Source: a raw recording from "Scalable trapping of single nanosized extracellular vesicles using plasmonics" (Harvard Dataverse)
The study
The authors manipulate single extracellular vesicles in liquid on a gold nanohole chip (geometry-induced electrohydrodynamic tweezers), combining an a.c. electric field, which drives fluid flow toward trap centres, with a 973 nm laser. There are no cells; vesicles are passive and move only by diffusion and applied forces.

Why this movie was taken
It examines one trap under a 6.3 mW laser and a 100 Hz a.c. pulse. Vesicles are commercial FITC-labelled CD63+ exosomes (30-150 nm; source cells unknown). Grey is fluorescence; a vesicle appears as an unresolved bright spot. The dark disc at lower centre is the chip's trap, with a central plasmonic aperture; fixed specks may be debris. The red circle is the authors' overlay marking the laser position, not signal. Laser: on in frames 1-43, off from 44. Field: off in frames 1-25, 100 Hz in 26-43, off from 44. There are 59 frames, 19.3 s of source playback; real frame interval and pixel size are unknown. The compressed video was shrunk, cropped and blurred, with repeated frames removed, so fine displacements and small brightness changes are unreliable.

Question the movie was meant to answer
How, if at all, does fluorescence at and around the aperture change in position or brightness across the laser and field settings?

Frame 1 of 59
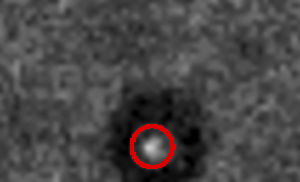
The system is probably one exosome held at a plasmonic aperture by light alone, since the laser is on and the a.c. field is off. Exosomes are bilayer-bound vesicles that cells release when multivesicular endosomes fuse with the plasma membrane, and the tetraspanin CD63 is a common marker of them. Here they are cell-free and passive. At 30-150 nm they diffuse quickly, and their small volume gives a weak optical force, so holding one with light alone requires light concentrated at the nanoscale. In such devices, the a.c. field drives electro-osmotic flow that carries vesicles to a stagnation zone and can keep them there without light (PMC13002945), while the laser-excited aperture creates a steep near-field gradient that attracts a vesicle only at very short range.

A single FITC bright spot sits inside the laser marker, within the dark trap region, and no comparable spot stands out in the surrounding fluid. The spot's width reflects optical blur, so it cannot give vesicle size or exclude two or more vesicles together. One frame also cannot separate optical trapping from a vesicle stuck to the gold. Light leaking through the aperture is an unlikely source, because empty apertures stay dark in a companion recording from the same study. The coming 100 Hz pulse, followed by switching off both laser and field, tests whether this fluorescence stays, shifts or leaves, and so what holds it.

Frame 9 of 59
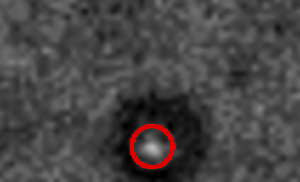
The vesicle fluorescence stays confined to the aperture with the laser on and no a.c. field, so electro-osmotic flow is not needed to keep it there over this interval. The spot remains inside the laser marker in every frame; its slight changes in shape and brightness are no larger than frame-to-frame noise and do not show the vesicle moving within the trap.

A free exosome of about 100 nm in water would typically diffuse a few micrometres in a second, so this persistence suggests that something restrains it, although the unknown real frame interval limits the argument. Near-field optical attraction is the likely cause: in a companion recording at the same laser power, the vesicle under the laser stayed when the field was cut while those in unlit traps drifted off within a few frames. Adhesion to the gold would look the same here. FITC shows no clear stepwise loss, and no second vesicle visibly joins the spot. Without the field, new arrivals would depend mainly on slow, random diffusion into a very short-range trap.

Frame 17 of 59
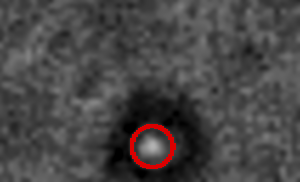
The presumed exosome remains held at the aperture under laser light alone, with no visible capture, escape or lasting displacement. The FITC signal stays within the laser marker throughout, and its slightly lopsided shape at frame 9 does not persist, so it is no evidence that the vesicle shifted or that a second one sat beside it.

The signal also shows no sustained dimming beyond flicker. That gives no sign of strong FITC bleaching, or of the vesicle breaking up and releasing labelled material, although CD63-bound dye on membrane fragments stuck to the gold could look the same. The surrounding fluid shows only changing grain, with no spot that can be followed toward the trap. This steady stretch is a baseline for the 100 Hz field, but still cannot separate optical holding from adhesion.

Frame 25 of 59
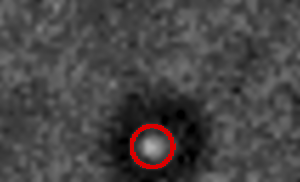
The presumed exosome is still confined to the aperture at the end of the laser-only period, with no visible escape or new arrival. Its FITC signal looks broad at frame 21, sharper at frame 22 and broad again by frame 25. That is flicker, not evidence of movement or of a second vesicle. In the surrounding fluid, faint specks come and go without forming a track toward the trap.

The coming field adds a different kind of force. Exosomes often carry negative surface charge from membrane lipids and sialylated glycoproteins, though the charge depends on source: semen vesicles were clearly negative and blood vesicles nearly neutral (PMC7601085). If this one is charged, a 100 Hz field should push it back and forth as well as driving fluid past it. A loosely held vesicle could be shaken or swept loose, while one held firmly by light or stuck to the gold could stay. Departure would therefore argue against firm adhesion, but persistence alone would not identify what holds it.

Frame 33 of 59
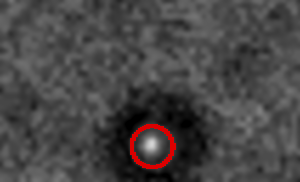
The presumed exosome stays at the aperture after the 100 Hz field comes on, but it settles into a slightly different, tighter position there. At frame 26 its FITC signal shifts by about 3% of the trap disc's diameter, becomes about a quarter brighter at its peak and roughly a fifth narrower, and it keeps this place and form through frame 33. The trap disc itself neither moves nor changes sharpness, so a chip shift or a general loss or gain of focus does not explain the step.

The field has therefore probably changed how the vesicle sits. The total FITC signal rises by only about 5%, so most of the brighter peak comes from the same light being gathered into a smaller spot. A second vesicle of similar brightness should have added much more, although a dim one could be hidden and compression makes the totals approximate. Flow or electrical forces could have pressed the vesicle closer to the gold, moved it to another part of the aperture or limited its jitter. No spot can be followed into the trap, and the surrounding grain shows no directed stream. Whether it now touches the gold cannot be told while both forces are on.

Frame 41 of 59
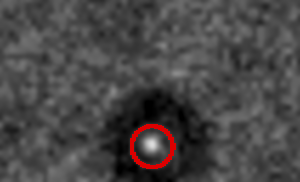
The presumed exosome remains held at the aperture under laser and 100 Hz field together, with no escape or new arrival visible. Its FITC signal keeps the compact form and slightly shifted position it took when the field came on, varying only by flicker through frame 41. This plateau supports one lasting change at field onset over a steady build-up, so there is no sign that the flow is adding vesicle after vesicle.

One field cycle lasts 10 ms, probably shorter than a camera exposure, so any back-and-forth electrical motion would appear as a widened spot. The spot has not widened, so any such motion is smaller than the optical blur. Near-field attraction, flow or electrical forces pressing the vesicle toward the gold, or adhesion could each limit it. The steady new position fits a vesicle that has been re-seated at the aperture, and the near-constant total signal makes an added vesicle of similar brightness unlikely, though a dim unresolved one cannot be excluded.

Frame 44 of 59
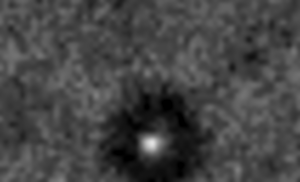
The presumed exosome is still at the aperture in the first frame after both laser and field go off, so release is not yet visible. Its FITC signal keeps its place and brightness; the lopsided shape at frame 42 and slight widening at frame 44 are within the usual flicker.

The spot's presence without the 973 nm laser argues against laser light scattered or emitted at the aperture as its main source, and empty apertures stay dark under the fluorescence light in a companion recording, so leaked excitation can contribute little. Optical attraction should vanish almost at once when the laser stops, and the driven flow soon after, leaving Brownian motion to carry a free vesicle away. Diffusion takes time and is slowed close to a wall: in the companion recording, vesicles in unlit traps took about three to nine frames to disappear after the field stopped. One frame, possibly straddling the switch-off, therefore cannot show adhesion. If the spot now leaves, the forces were holding a vesicle reversibly; if it stays, adhesion to the gold becomes more likely.

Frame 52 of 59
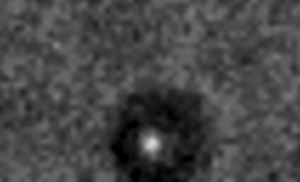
The presumed exosome is still at the aperture nine frames after laser and field went off, so neither force is needed to keep it there now. Its FITC signal stays in place through frame 52, with shape and brightness changes no larger than flicker, and no spot can be followed away into the fluid.

Adhesion to the gold is now the leading explanation. In a companion recording played at the same frame rate, seven vesicles in unlit traps all left within nine frames once the field stopped, so a free vesicle would probably have gone by now, although real frame intervals are unknown. Vesicle membranes and their proteins can bind gold through van der Waals attraction, adsorption or thiol contacts. The low-frequency field may have pressed the vesicle into contact, which would fit its shift and tightening at field onset. That shift also argues against a vesicle rigidly fixed from the start, so optical holding remains the better account of the laser-only phase; a loose early tether cannot be excluded, since the laser was never turned off before the field.

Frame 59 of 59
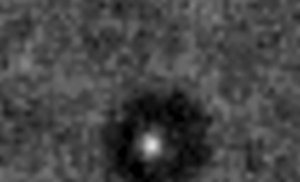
The presumed exosome is still at the aperture when the movie ends, 16 frames after laser and field went off. Its FITC signal keeps its place and brightness within flicker, and no escaping vesicle can be followed into the fluid, where a faint patch at frame 59 appears in that frame only.

The longer persistence strengthens adhesion to the gold as the explanation, because it now clearly outlasts the release of unheld vesicles in the companion recording. The 100 Hz pulse may have caused the binding: an exosome that electrical or flow forces push through the thin layer of ions and water at the gold could reach short-range van der Waals attraction or protein contacts, which then need no power. The shifted, more compact signal kept since field onset fits a vesicle that was re-seated and then stayed attached, but does not prove it. Without a laser-off test before the pulse on this same vesicle, a loose earlier attachment remains possible. The spot also cannot show whether the membrane stayed intact.

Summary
Exosomes are small membrane vesicles released by cells; here one, presumably, sits at a gold aperture as a passive particle. In this type of device, a.c.-driven flow delivers vesicles and the laser-excited near field holds them at short range. Capture itself is not seen, because the FITC-labelled spot is already present at frame 1. Under laser alone (frames 1-25, roughly the first 8 s of playback if frames are evenly spaced), the presumed vesicle stays put and its signal is broad and flickering. When the 100 Hz field is added (frames 26-43, about 8-14 s), the signal shifts in one step by about 3% of the trap disc's diameter and becomes brighter at its peak and more compact, without visible escape or arrival. After laser and field go off (frames 44-59, about 14-19 s), the signal remains, still compact and in its new place. The vesicle therefore needs neither force to stay by then. The likeliest account is that the low-frequency pulse pressed an optically held vesicle against the gold, where short-range attraction bound it. Real time is unknown.

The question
The fluorescence does not leave the aperture under any setting, but it changes once. It is broad under laser alone (frames 1 and 17); at field onset its peak rises by about a quarter, its width falls by roughly a fifth and its centre shifts slightly (frame 33), and all three persist after both are off (frames 44 and 59). The total signal rises by only about 5%, so the light is mostly redistributed rather than added. The trap disc stays still and equally sharp, which argues against a chip shift or a general focus change. In a companion recording from the same study, empty apertures are dark, a vesicle under the laser stays when the field is cut, and seven in unlit traps leave within nine frames. Persistence for 16 frames without power is therefore best explained by attachment, and leaked excitation light is unlikely. Whether the pulse caused attachment remains unproven: this vesicle had no laser-off test before the pulse, though its shift at field onset argues against rigid sticking from the start. Compression makes the exact values approximate, and a dim second vesicle remains possible.

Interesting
First, the vesicle's signal narrows and shifts together at field onset and keeps both changes after switch-off. This could mean that an optically held vesicle lost its freedom to move on being pressed to one contact point. Laser-only holding does not by itself broaden the signal in the companion recordings, so this vesicle may have been loosely seated. Confidence is moderate; tracking raw, fast frames and comparing vesicles with and without the pulse would test it.

Second, the FITC signal shows no obvious loss after the presumed attachment. Gold usually quenches dyes within several nanometres, so much of the label may remain farther away, as on a vesicle that has not fully flattened. Confidence is low, since aperture enhancement could offset quenching. Fluorescence lifetime, separate membrane and lumen dyes, and electron microscopy could check vesicle shape and integrity.

Third, no further vesicle is seen joining during the pulse. Vesicles may be scarce, or an occupied aperture may exclude others. Confidence is low, because dim exosomes could be missed. Varying concentration and mixing two label colours would distinguish these.

